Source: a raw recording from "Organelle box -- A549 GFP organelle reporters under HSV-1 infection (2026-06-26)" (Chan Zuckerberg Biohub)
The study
Live human lung adenocarcinoma A549 cells, each well carrying one GFP-tagged organelle marker, are filmed uninfected or infected with mCherry-tagged herpes simplex virus 1 (HSV-1) at MOI 3. The aim is not stated; the layout allows organelle reporters to be compared with and without virus.

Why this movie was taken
It is one of 32 infected fields for this marker (wells B6, C6), beside 9 uninfected fields (well A6); it was not chosen for what it shows. Top left: GFP-tagged CLTA, a marker for clathrin-coated vesicles, as a maximum projection that may not span the cells' whole depth. Top right: label-free phase reconstructed from brightfield, one plane. Bottom left: the virus's mCherry, a marker of infected cells, one plane. Bottom right: Hoechst (DNA), one plane. Spinning-disk confocal, 0.352 µm per pixel; 7 frames, every 3 h from 0 to 18 h after virus was added. Cells can move, divide or detach unseen between frames. Fluorescence is shown at gamma 0.7 with fixed contrast; the brightest parts can saturate. Bleaching, drift and focus are uncorrected.

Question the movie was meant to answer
Do the clathrin reporter, cell shape, nuclear DNA and viral mCherry signal change over 18 h after virus is added, and if so, how and when?

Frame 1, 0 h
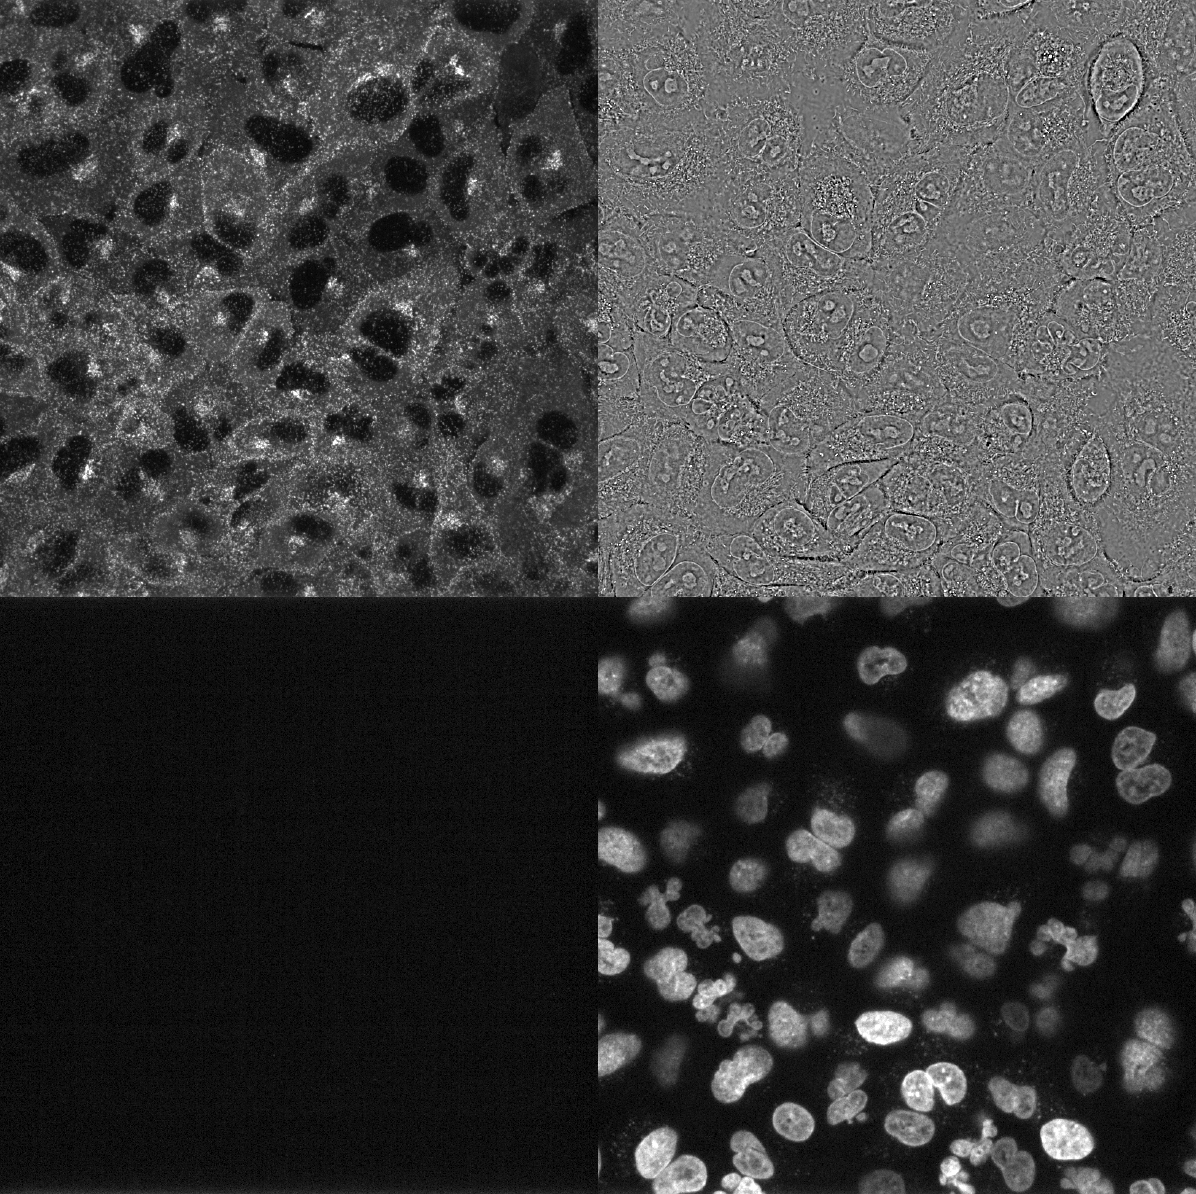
These A549 cells form a nearly confluent epithelial sheet whose membrane traffic depends partly on clathrin. CLTA, clathrin's light chain A, joins coats that pinch vesicles from the plasma membrane during endocytosis and from the trans-Golgi network and endosomes during sorting. Both pools are probably visible: CLTA forms fine puncta throughout the cytoplasm and dense clusters beside many nuclei, the usual trans-Golgi/endosome position, over a diffuse signal likely to be unassembled clathrin. The nuclei largely exclude it.

HSV-1 is known to deliver its genome to the nucleus, express genes in waves, replicate DNA there and use cytoplasmic membranes to envelop new capsids, so infection could disturb clathrin sorting, nuclear organisation and cell adhesion. At MOI 3, Poisson statistics predict that about 95% of cells receive at least one infectious particle.

For now the cells show their starting state. No mCherry rises above background, as expected before viral expression, though this does not exclude particles already bound. Most cells are flat and spread, with clear nucleoli in phase. Many nuclei are already lobed or split into several small bodies; this is too early for a viral effect and probably reflects earlier faulty divisions, so later nuclear irregularity alone cannot be credited to HSV-1.

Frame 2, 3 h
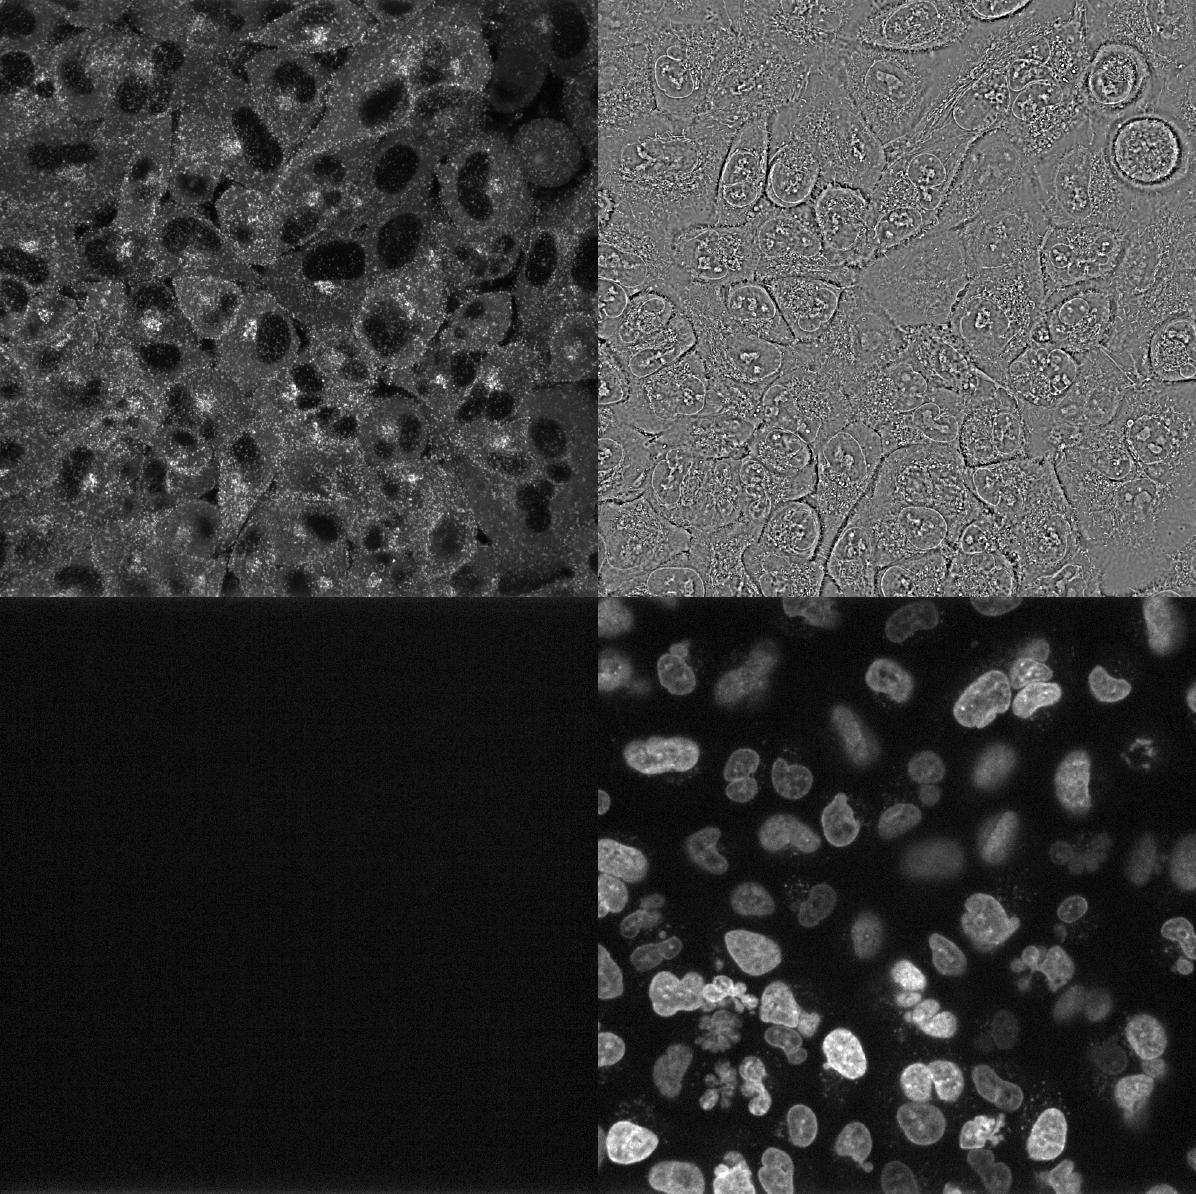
The A549 cells have begun to pull apart, with no viral expression detectable yet. Dark gaps now separate some neighbours in the CLTA view, and more cells look compact with sharply defined borders in phase. Early loosening of adhesion by HSV-1 is possible, but ordinary movement or a response to handling could do the same, and a change of focus may sharpen the phase borders.

The absence of mCherry does not mean the virus is idle. In other cells, HSV-1 immediate-early proteins appear within a few hours, and mCherry may lag because of its promoter or slow maturation.

Clathrin sorting looks intact: most cells keep CLTA puncta and juxtanuclear clusters. One cell has rounded up, its DNA condensed into a broken ring and its CLTA mostly diffuse with no obvious cluster. This is probably early mitosis, when the Golgi disperses, though early death is possible. Most other nuclei keep their nucleoli and varied lobed shapes, with no consistent DNA rearrangement.

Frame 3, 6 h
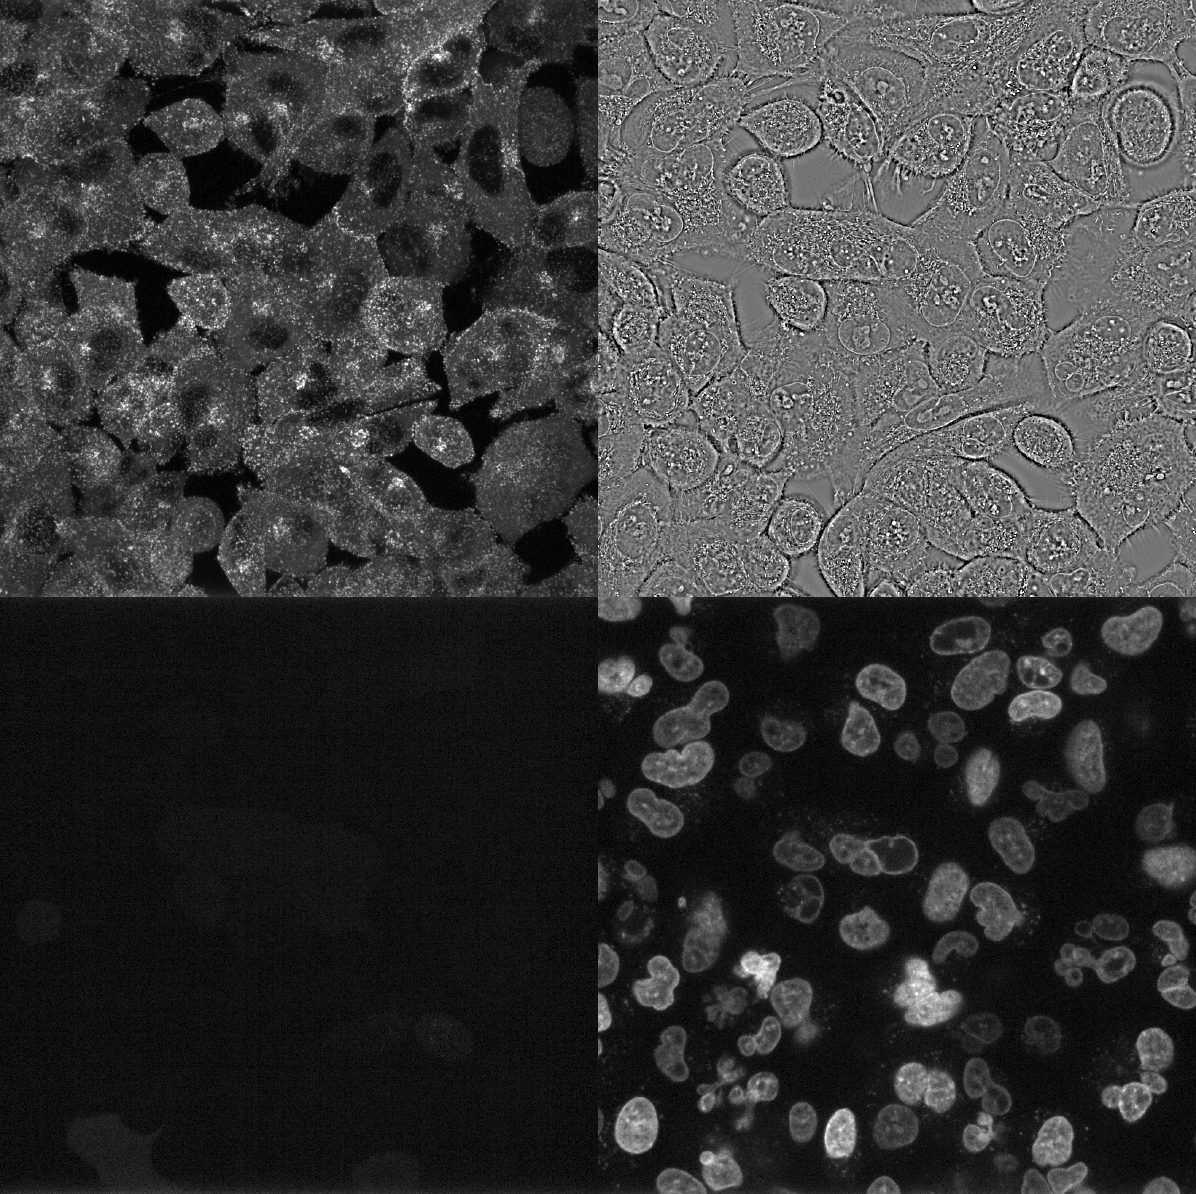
HSV-1 has probably entered its DNA-replication phase in some A549 cells. Several nuclei now hold large Hoechst-poor spaces, with DNA pushed to a thin rim or into strands; one lobe is almost an empty ring. HSV-1 replication compartments are known to grow this way, displacing host chromatin, though no viral DNA or protein marker confirms them here. Faint mCherry appears in a few cells, including some with hollow nuclei, which supports infection. Other hollow nuclei lack detectable mCherry, so the reporter probably lags behind the virus or varies between cells.

The sheet is opening faster: gaps have widened, and more cells have retracted or rounded, some trailing thin fibres, as expected if infection weakens adhesion and the cytoskeleton. CLTA puncta persist even in rounded cells, so coats still assemble; juxtanuclear clusters look looser in many cells, but rounding also changes the projection.

The cell I called probably mitotic apparently remains round and undivided three hours later, making ordinary mitosis less likely.

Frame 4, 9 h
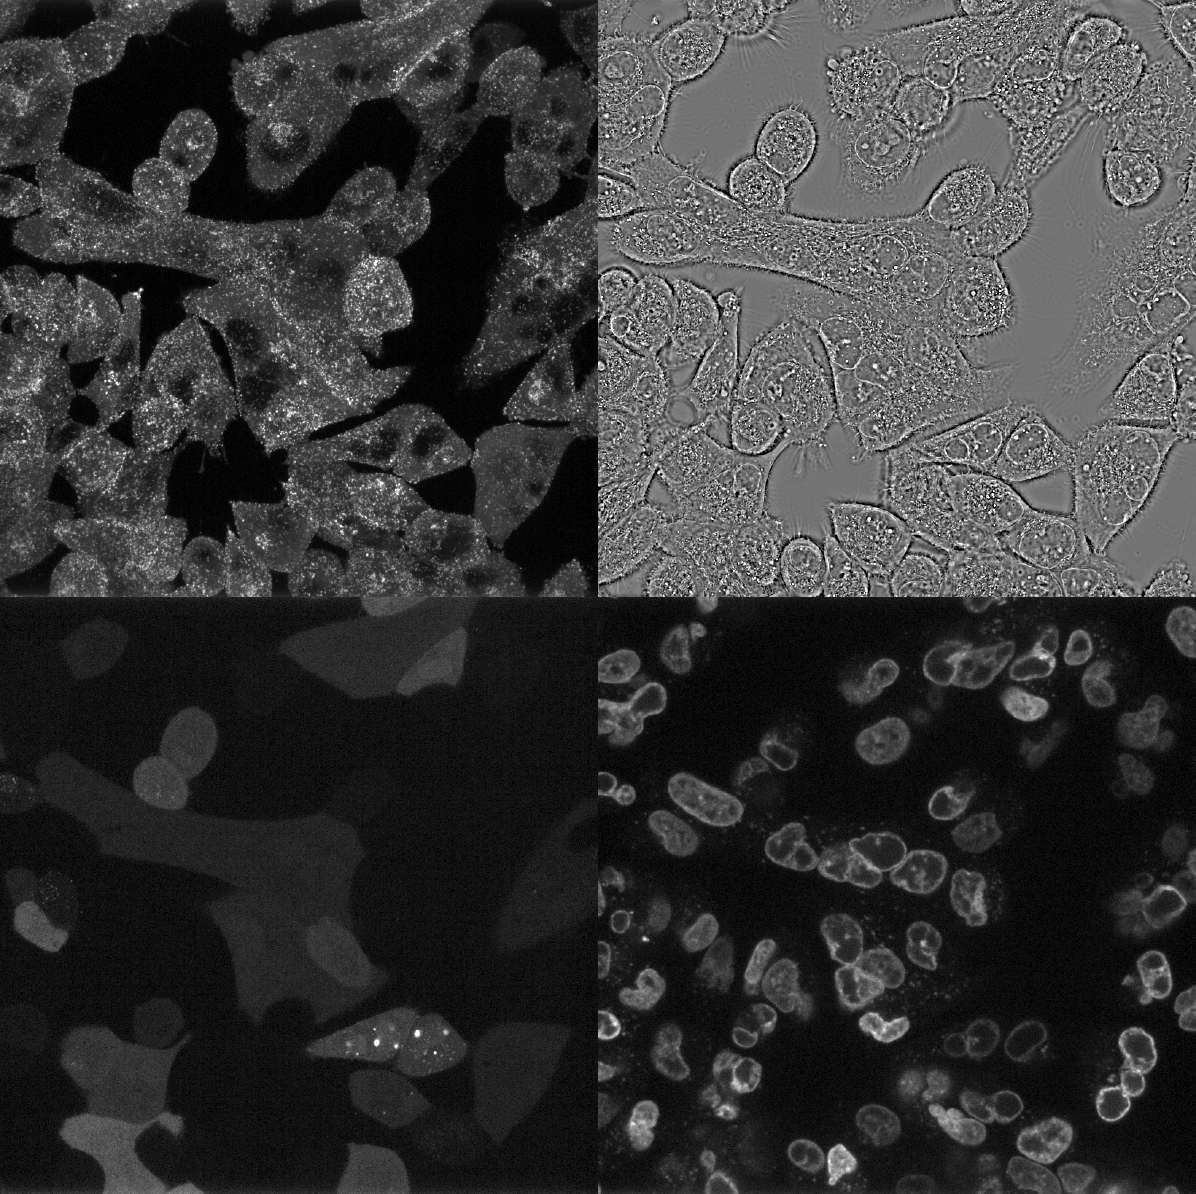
HSV-1 expression has gone from a few detectable cells to a large, uneven share of the sheet. Many cells now fill with diffuse mCherry, while others stay dark. Hollow nuclei, with Hoechst-rich rims around DNA-poor interiors, have risen to roughly two in five from about one in seven, strengthening the case that replication compartments are displacing chromatin. Most are in mCherry-positive cells, and most other nuclei are in dark ones, but a few hollow nuclei still lack the reporter. Two adjoining cells with weakly stained nuclei hold bright mCherry spots and a few others finer specks, perhaps viral protein assemblies or aggregates.

The sheet's retraction has accelerated: cell-free area grows from about 7% to 24%, leaving rounded cells and retraction fibres, consistent with weakening adhesion, though some cells may have moved or detached unseen. Several multinucleate cells still look separate from their neighbours. A long mCherry-positive one is slightly dimmer than the flat cell it touches, with a CLTA-rich seam between them; another is divided by a clear gap from a dark triangular cell with hollow nuclear lobes.

CLTA puncta persist in mCherry-positive cells, so coats remain. Compact juxtanuclear clusters are fewer, suggesting trans-Golgi/endosomal dispersal, though cell shape and projection could contribute.

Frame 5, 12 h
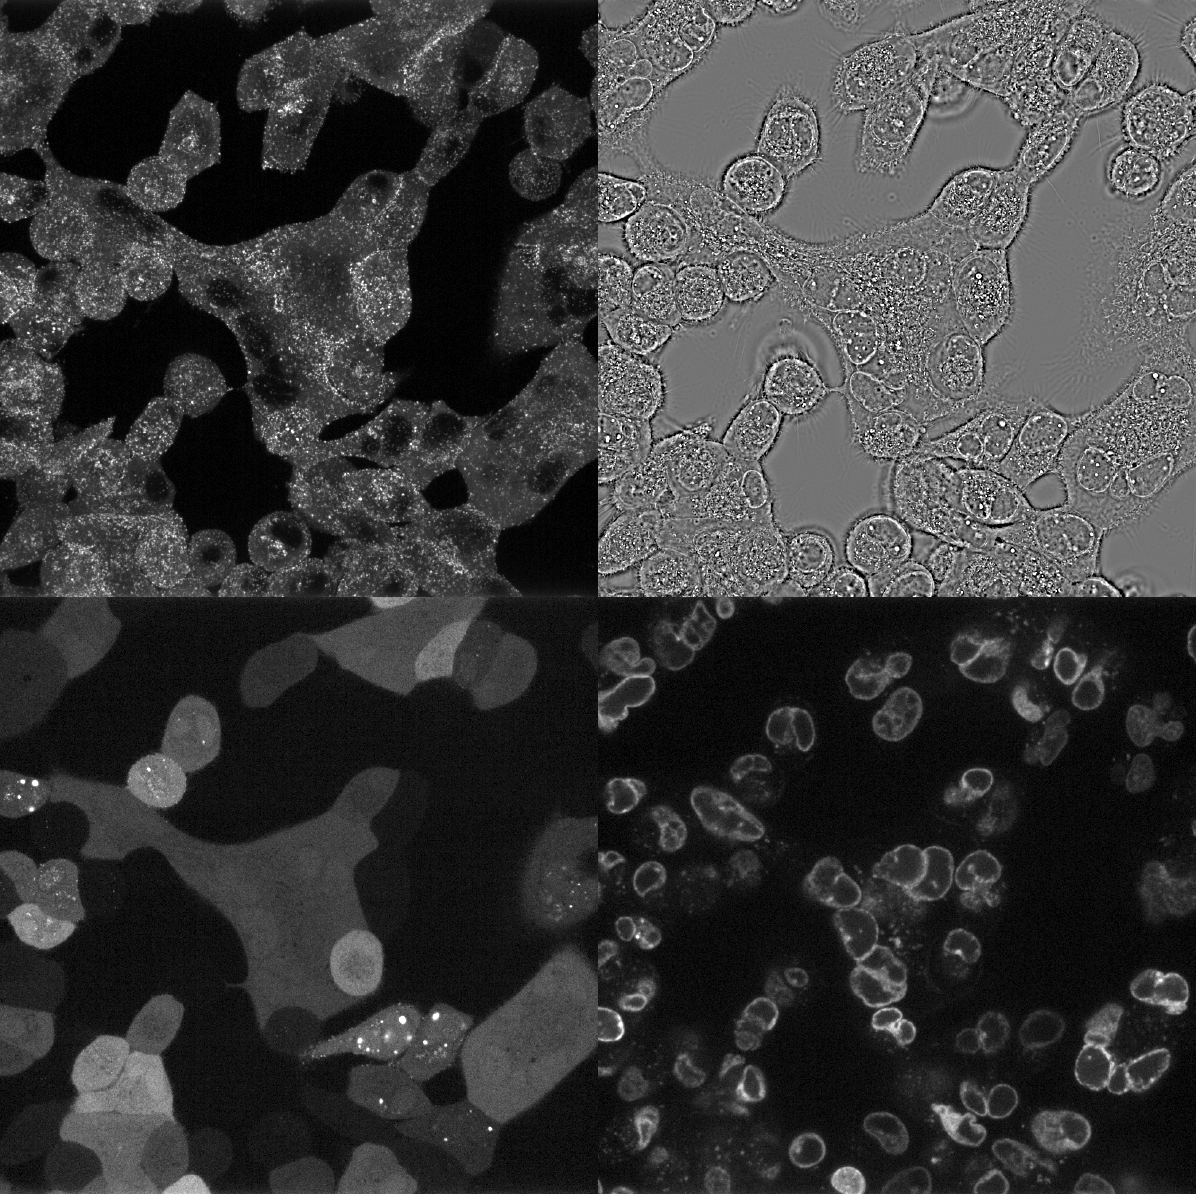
HSV-1 probably makes at least one pair of A549 cells fuse during this interval. At 9 h a multinucleate mCherry-positive cell and a dark triangular neighbour with hollow nuclear lobes were divided by a clear gap. Now one large cell occupies both places: its mCherry is nearly even, both sets of hollow nuclei lie inside, and phase shows no border between them. HSV-1 glycoproteins can join membranes. One cell sliding over the other remains possible, but would not easily explain the shared mCherry.

The long cell and the flat cell beneath it may have fused too: their small mCherry difference has gone and their nuclei lie closer together. A round cell at their upper edge remains dimmer, and another neighbour much brighter, so both are probably separate.

Expression has strengthened in most positive cells and appears in several that were dark, so infection is advancing asynchronously. Bright spots form in additional cells. In the earlier spotted pair some overlap nuclei, so nuclear viral assemblies are possible, though I don't know what mCherry is fused to.

Hollow, thin-rimmed nuclei are now the common form, consistent with continued chromatin displacement. More cells round up while others stay linked in strands. CLTA puncta persist, and some cells keep dense clusters, so any trans-Golgi/endosomal dispersal is incomplete and varies between cells.

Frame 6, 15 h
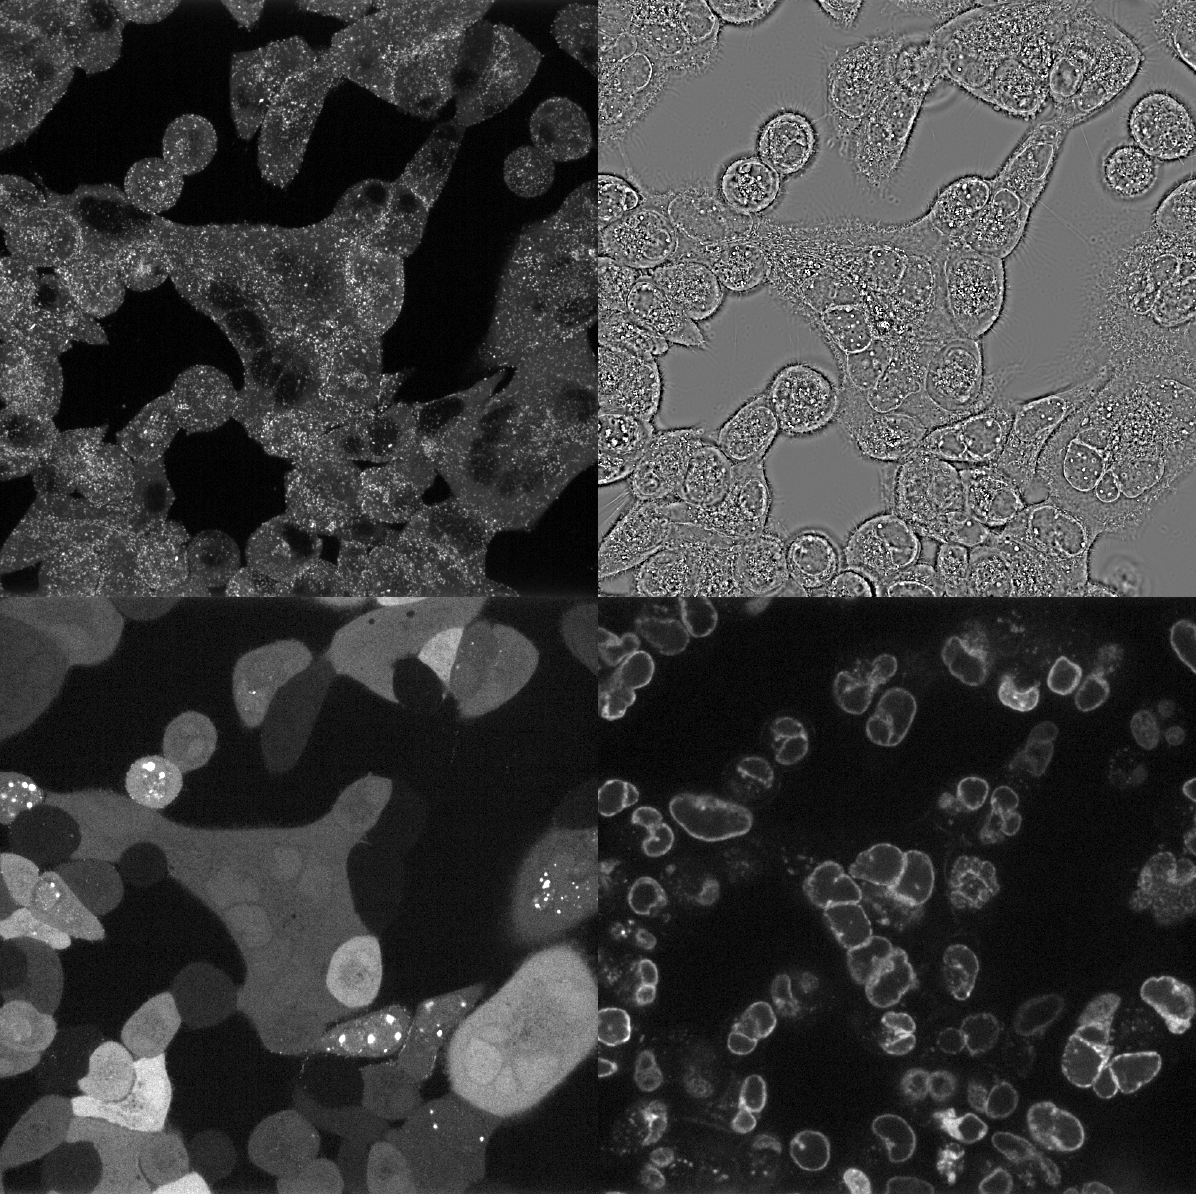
HSV-1 expression keeps strengthening while the sheet stops opening. The rise is steepest in the large multinucleate cell that joined its neighbour's territory: its mCherry more than doubles and stays continuous around all its nuclei, as expected of one shared cytoplasm.

In the other large multinucleate cell, hollow nuclei lie packed side by side. The dim round cell at its lower end has brightened strongly but remains about 20% dimmer than the adjoining cytoplasm and keeps its phase outline. It is therefore probably a separate cell catching up in expression, not one that has mixed its contents. The brighter rounded neighbour is also still separate.

In both large cells nuclei stand only about a tenth above cytoplasm, as they did at 12 h, consistent with a diffusible mCherry product that enters them. Bright spots have grown or brightened in several cells, including a rounded one, so viral assemblies or aggregates are probably accumulating there.

Single cells continue to round, but cell-free area stays near 30%, so net retraction has stopped. Thin-rimmed, DNA-poor nuclei persist at about the same frequency, and a few nuclei are bright and fragmented, possibly dying. CLTA puncta remain but look more evenly scattered, with fewer dense clusters, consistent with continued trans-Golgi/endosomal dispersal without loss of coats.

